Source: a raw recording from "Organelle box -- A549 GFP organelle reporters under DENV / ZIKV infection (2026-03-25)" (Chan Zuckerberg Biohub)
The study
Live A549 human lung adenocarcinoma cells, each well carrying one GFP-tagged organelle marker, were imaged in 3D every 6 h on a spinning-disk confocal in two uninfected wells, one dengue-infected well and one Zika-infected well. The collection allows each marker and cell appearance to be compared between conditions.

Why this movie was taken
It is one uninfected control field (well A3) of the ACTB set; no virus was added. Left: GFP-tagged ACTB, a marker for the actin cytoskeleton, as the archive's maximum projection, which may not span the full cell depth; gamma 0.7, fixed contrast, brightest parts can saturate. Right: label-free phase of the same field, one plane, reconstructed from brightfield. There is no separate nuclear or infection channel. Four frames, at 0, 6, 12 and 18 h after the first frame; frame 3 (12 h) is black because no cells were in focus, so three are usable. 0.353 µm per pixel (GFP reduced in size). Bleaching, drift and focus were not corrected, and cells can move, divide or detach unseen between frames. Fields of one well may overlap and are not independent replicates.

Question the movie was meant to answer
Without virus, how do GFP-ACTB signal, cell shape and cell coverage compare across the usable time points, as a baseline for infected wells?

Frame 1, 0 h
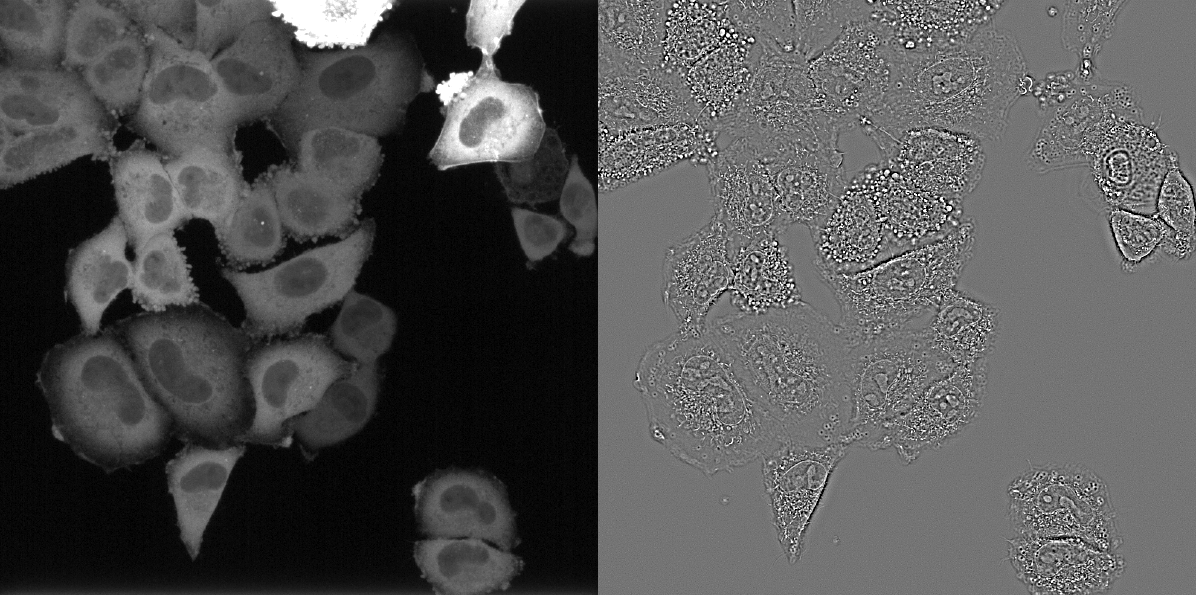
A549 cells are lung adenocarcinoma cells that grow as adherent epithelial islands. Actin in these cells cycles between soluble monomers and filaments, which build the cortex, protrusions and contractile bundles that set cell shape, adhesion and movement. GFP-ACTB reports both pools. With no virus added, this well shows how much that signal, cell shape and coverage vary on their own, for comparison with dengue and Zika wells.

At the start, the cells form a spread, subconfluent colony with a few outlying groups, covering a little over half of the field (about 53%). ACTB is mostly a diffuse cytoplasmic haze, dimmer over the oval or kidney-shaped nuclei, as expected if much of the tagged actin is unpolymerised; other cells export nuclear actin actively through exportin-6 (PMC6694222). Filament-rich structure shows mainly at edges: the bright cell in the close-up has a thin cortical line along its straight or inward-curving margins, probably actin under tension between adhesions. Many free margins carry small knobs, about 2 µm across, which could be blebs, ruffles or retraction remnants.

ACTB level differs widely between neighbours, most likely reflecting reporter expression and cell thickness. The brightest cell, only partly in the field, saturates the signal but carries the same marginal knobs and phase-visible beads as some moderate neighbours, so nothing marks it as dying. A beaded, ACTB-rich cluster beside the close-up's bright cell could be blebs or a shed fragment.

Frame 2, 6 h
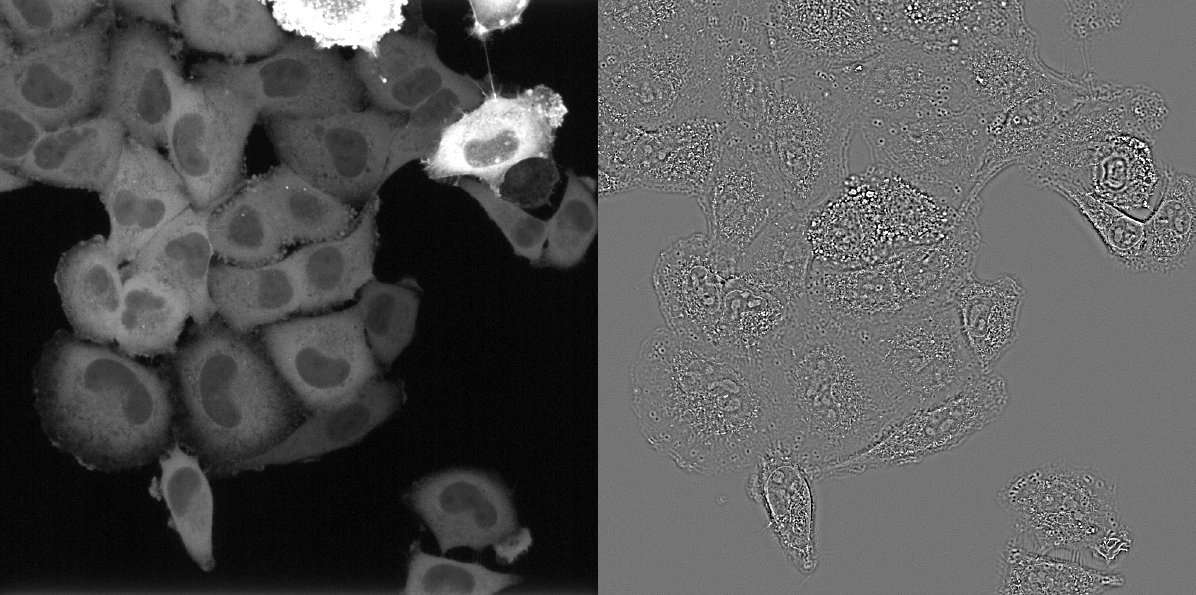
The colony is consolidating: cells have spread and pressed together, so covered area rises from about 53% to 60%, the central gaps have narrowed and dim cells now link the colony to the bright cell. Smooth, inward-curving free edges probably reflect actomyosin tension between adhesions, while new protrusions probably drove the gap closure.

Knobs have disappeared from many margins but persist around the central pair, which still looks granular in phase. Loss of knobs with spreading fits blebs, ruffles or retraction remnants taken back into the surface better than a fixed feature. Just below that pair, a cell body with one nucleus at 0 h now appears to hold two, each about two-thirds to three-quarters of the earlier nucleus's area and with no clear boundary between them. An unseen division is the likeliest reason, although merged neighbours are possible.

Around the bright cell, ACTB marks fine spikes and a thin strand where a thicker bridge joined its bright neighbour, suggesting they pulled apart. The outlying pair also separated, leaving fine strands like retraction fibres, and one of them carries a folded, ACTB-rich lobe, probably a ruffle. ACTB stays mostly diffuse and uneven between cells, and its typical level outside saturated cells has not changed.

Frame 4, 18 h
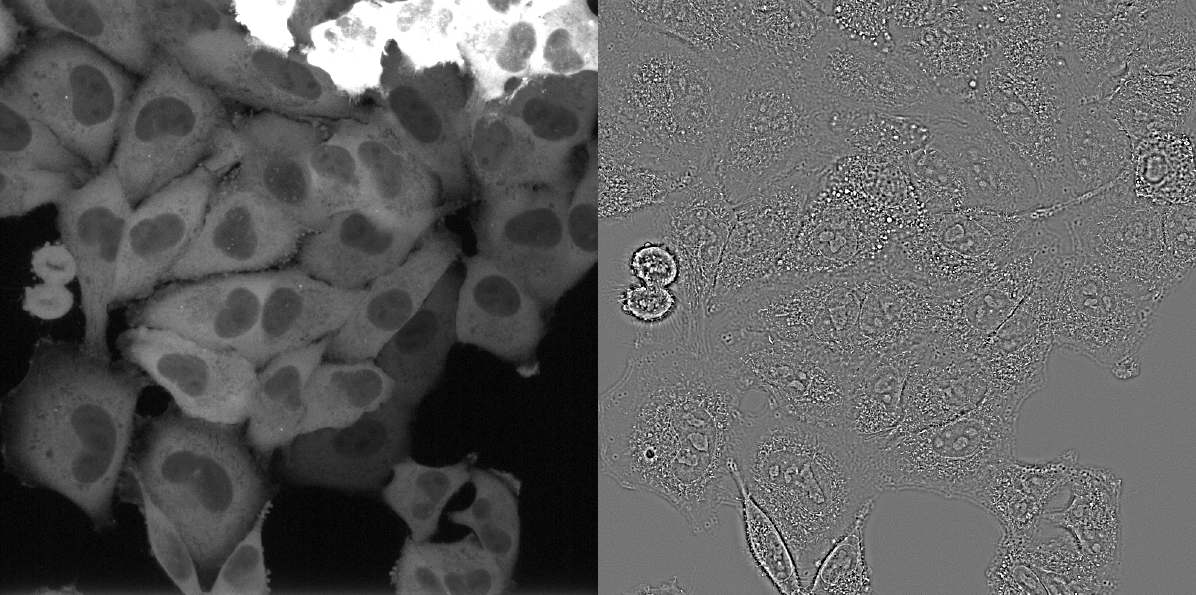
The colony is growing into a nearly continuous sheet that now covers about 80% of the field. Countable nuclei have risen from about 30 to roughly 40, and cells fill the bay beneath the former bright cell, leaving only a small opening. Division, spreading and migration probably all contribute, but the 12 h gap prevents assigning each newcomer.

Beside the sheet, one cell is caught finishing mitosis. Two rounded, refractile halves join through a narrow waist, and each holds a thin ACTB-poor bar lying parallel to its partner and across the division axis, as separated chromosome plates would. This places the pair in late anaphase or telophase and makes death unlikely. In other cells a stiffened actomyosin cortex produces this rounding, while retraction fibres keep the cell loosely attached (PMC7423972). Below the colony, two spindle-shaped cells now flank a large cell where one lay before, possibly after another division. The outlying pair has become a larger group around a gap and now touches the sheet; two of its cells contain a large and a small nuclear body, like one of the original pair.

Several high-ACTB cells now form a flattened, partly saturated patch with clear nuclei, which suggests related high expressers, though lineage is unseen. Elsewhere ACTB stays diffuse, lower over nuclei and at the same typical level as at 6 h; knobs and phase-visible granules persist around some central cells. This uninfected field therefore changes substantially in coverage and shape without an obvious wholesale actin rearrangement.

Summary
A549 cells build an epithelial sheet by adhering, spreading, migrating and dividing, and actin supplies the cortex and protrusions for each step. GFP-ACTB reports both filaments and soluble monomer. Here it stays mostly diffuse in the cytoplasm and lower over nuclei, with filament-rich edges and spikes.

At 0 h the cells form a gapped, subconfluent colony, and many of their margins carry small knobs, probably blebs, ruffles or retraction remnants. By 6 h the cells have spread and pressed together, narrowing the gaps; many margins have smoothed, and separating neighbours leave thin strands. By 18 h the sheet is nearly continuous with more nuclei in view, although open substrate remains around part of its margin. Growth, spreading and entry from outside the field probably all contribute. One cell at 18 h is in late anaphase or telophase, with two rounded halves, a waist and a parallel ACTB-poor bar in each half, so division is at least one source of the new cells. Very bright cells form a spread patch by then, so high reporter signal did not prevent spreading.

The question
The movie answers this partly. Cells cover about 53%, 60% and 80% of the field at 0, 6 and 18 h, and countable nuclei go from about 28 to 30 to roughly 40. Cells change from knob-edged, gapped groups to a closer-packed sheet of polygonal and elongated cells, while a few large, flat cells persist. Typical GFP-ACTB stays diffuse and uneven between cells, and the median outside saturated areas is essentially constant (78, 77 and 77 grey levels), although bleaching and cell thickness could offset a real change. The bright area grows because high-signal cells spread, multiply or enter; saturation prevents measuring them. The 12 h state is unknown, and focus drift and the projection limit intensity comparison. One field cannot define normal variation, but an uninfected field from each of the two wells also fills in, from about 59% to 90% and from 40% to 62%. Rising coverage is therefore the baseline, and infected wells should be compared at matched times and densities. This movie alone shows nothing about infection.

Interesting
1. Two nuclei seem to share one cell in the colony's centre at 6 h, and a similar paired-nucleus cell is there at 18 h. Nearby large cells keep kidney-shaped or lobed nuclei throughout. Failed cytokinesis or polyploidy could explain both, but the 6 h pair could equally be recent daughters: each nucleus is two-thirds to three-quarters the area of the single earlier one. Confidence is low to moderate, because boundaries and identities are uncertain. Membrane and DNA labels with imaging every 10 min would test it.

2. Refractile granules in phase often coincide with knobby ACTB margins, and both become less widespread after 0 h. They could be surface blebs from a recovering state, or lipid droplets or lamellar bodies inside the cells. In other cells, rounding stores excess surface in bleb-like protrusions (PMC4807848), so spreading could draw on such a store. The association is moderately clear, its cause unknown, and the single phase plane makes granule visibility depend on focus. Membrane and lipid dyes in 3D, plus myosin inhibition, would separate these.

3. A low-ACTB cell beside the bright one has concentric, refractile rings around its nucleus at 0 and 6 h, and a cell with the same rings lies among neighbours at 18 h, probably the same one. At 0 and 6 h its nuclear region is brighter than its cytoplasm, the reverse of its neighbours, though glare or overlap from the saturated cell could contribute. It could be a thick cell whose nucleus acts as a lens, a cell-in-cell structure or a dying cell; persistence for 18 h would argue against rapid death. Confidence is low. Full z-stacks with membrane and viability dyes would decide.

